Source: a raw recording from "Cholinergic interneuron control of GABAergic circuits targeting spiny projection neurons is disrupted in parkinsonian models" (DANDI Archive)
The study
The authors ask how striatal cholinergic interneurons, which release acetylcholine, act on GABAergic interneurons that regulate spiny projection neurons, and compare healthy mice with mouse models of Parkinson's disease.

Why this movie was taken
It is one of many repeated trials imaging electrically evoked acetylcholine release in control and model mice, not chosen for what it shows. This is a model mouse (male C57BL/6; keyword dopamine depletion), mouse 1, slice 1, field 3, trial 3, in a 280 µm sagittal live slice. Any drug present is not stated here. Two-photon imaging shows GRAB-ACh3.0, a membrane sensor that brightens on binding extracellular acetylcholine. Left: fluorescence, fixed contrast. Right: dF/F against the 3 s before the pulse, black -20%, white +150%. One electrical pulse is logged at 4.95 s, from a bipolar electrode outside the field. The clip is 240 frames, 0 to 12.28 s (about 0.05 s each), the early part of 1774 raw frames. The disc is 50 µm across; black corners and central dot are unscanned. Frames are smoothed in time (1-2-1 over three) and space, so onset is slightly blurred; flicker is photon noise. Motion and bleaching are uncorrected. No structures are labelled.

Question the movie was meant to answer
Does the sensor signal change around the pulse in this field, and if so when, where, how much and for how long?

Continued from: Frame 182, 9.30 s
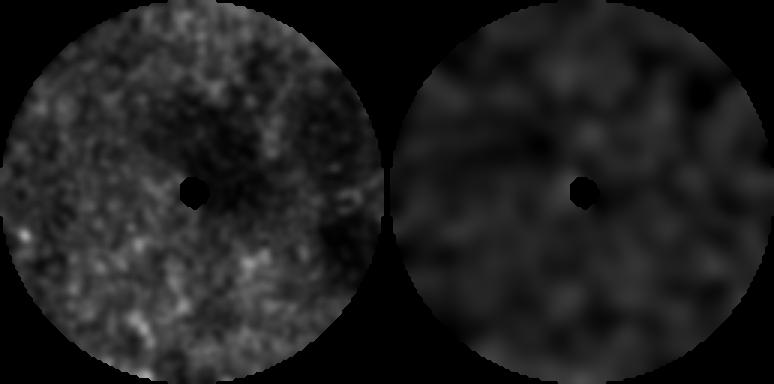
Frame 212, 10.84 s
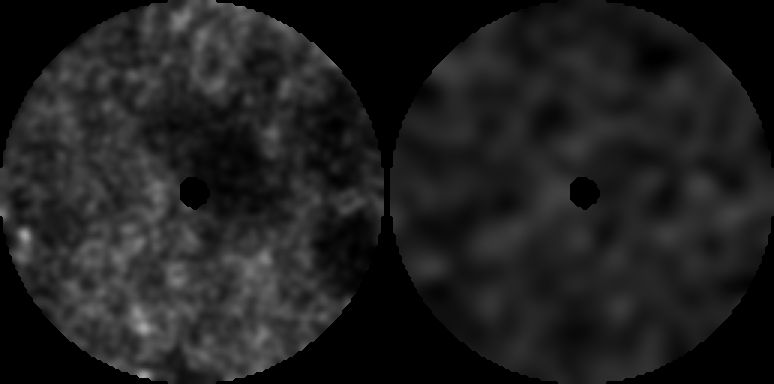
The cholinergic axons remain at their pre-pulse balance 4.4 to 5.9 s after the pulse: the neuropil averages about zero dF/F, within a percent, with no second release, sustained dip or clear drift. Acetylcholine tone therefore seems to have returned to its earlier level, although a change of a few percent, or one cancelled by slight bleaching, would be missed.

The brightest local patch, about 30% in dim neuropil between the central dim zone and the upper one near the edge at 9.81 s, has vanished two frames later. A dark spot about 5 µm wide beside the central dim zone at 10.58 s is largely gone by 10.84 s. Sensor that took several tenths of a second to dim after the pulse should have left a fading trace of real release, and a local fall in acetylcholine so small and brief is unlikely. Photon noise over weak resting fluorescence explains both better. The small ring and dim zones stay in place, so the tissue is still stable.

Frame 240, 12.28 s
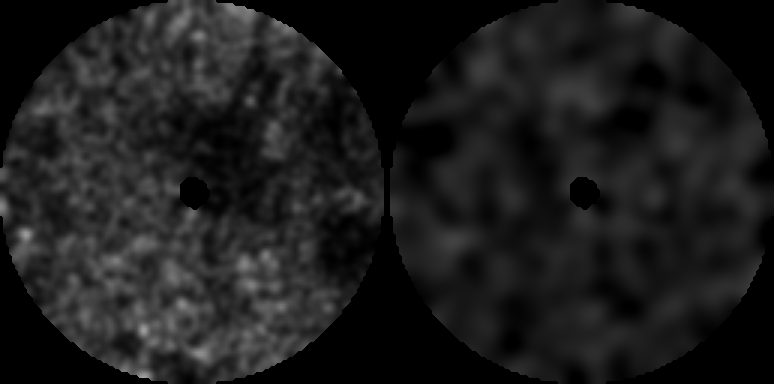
The cholinergic axons stay at their pre-pulse balance 5.9 to 7.3 s after the pulse. Neuropil dF/F averages about 1-2% below zero, which slow bleaching can explain, with no second release or sustained dip. Neuropil above the scan centre reads about 20-25% at 11.56 s but has faded by 11.82 s, and the dark spots in and near the dim zones at 12.28 s are new, so both fit noise better than local changes in acetylcholine. The dim zones persist, so the tissue has not shifted noticeably.

Overall, one pulse probably made many varicosities release acetylcholine almost together, raising the sensor to about 110% on average across the neuropil within roughly 0.1 s. The signal then fell with a time constant near 0.35 s, left a small slow tail, and was back to baseline about 2 s after the pulse. Other fields with the same sensor returned sooner, so here acetylcholine clearance, and not only sensor unbinding, probably shaped the fall. This model-mouse slice can therefore still release acetylcholine strongly, but whether release is altered by dopamine loss needed more than one trial here: it needs control slices and repeats.

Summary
Cholinergic interneuron axons release acetylcholine from scattered varicosities, and acetylcholinesterase breaks it down; GRAB-ACh3.0 reports what reaches cell surfaces. From 0 to 4.83 s the neuropil showed only unstable flicker on a resting level that sank by a few percent, probably from bleaching. No release was resolved, although steady tone would be hidden by dF/F. Around the logged pulse at 4.95 s, many axons probably fired together. Sensor brightened in central neuropil at 4.88 s (early because of time smoothing), reached 60-90% there at 4.93 s, and averaged about 110% across the neuropil by 5.04 s. The signal was falling by 5.14 s, in centre and rim alike, as expected from clearance throughout the tissue. It was near half at 5.29 s, about 14% at 5.75 s and 6% at 6.22 s; a field-wide tail of about 5% lasted to 6.73 s, then the signal settled at zero from about 6.9 s. Dim zones, probably somata or fibre bundles with little sensor, responded weakly. No clear field-wide second release or sustained dip appeared up to 12.28 s, and the tissue held its position.

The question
Yes, the signal changes around the pulse, and for this field and trial the movie answers clearly. Onset shows at 4.88-4.93 s, within smoothing error of the pulse. Neuropil throughout the field brightens, while the dim zones respond little. The peak averages about 110% (half of the neuropil lies between 100 and 122%) and comes near 5.04 s. The signal halves in about 0.3 s and reaches a tenth of its peak in about 0.9 s; the main time constant is near 0.35 s, followed by a slower tail, and baseline is reached about 2 s after the pulse. Exact latency and spatial order are only partly answered, because smoothing and scan timing blur them. One trial cannot show whether dopamine depletion changes release, nor can dF/F give acetylcholine concentration.

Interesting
1. The decay is slow for this sensor. In five other fields, control and model, the signal reached a tenth of its peak in about 0.5-0.6 s, and it fell with a time constant of about 0.2-0.25 s in most, so unbinding alone does not explain 0.35 s plus a tail here. A larger release, slower acetylcholinesterase clearance or some late release could. I am fairly confident of the shape but not of the cause. In other slice work, an inhibitor of acetylcholinesterase prolonged GRAB-ACh3.0 signals after single pulses (PMC13449880); testing one in this field, and repeating the trial, would help.

2. Central neuropil brightened before the rim. Other fields show the same order at the same moment, so scan timing explains it, and a spreading front is unlikely. Line scans, or a reversed scan order, would confirm this, and tetrodotoxin would test whether axonal firing is required.

3. Neuropil bordering the central dim zone stayed at about 37% near 5.9 s, when the field was near 12%, and remained above it to about 6.7 s. This exceeds chance patches in unstimulated periods, so a small late release or slow clearance beside a soma is possible. My confidence is low; averaged trials in the same field would decide. They would also show whether a small pause in firing hides below baseline, where this trial shows no sustained dip.

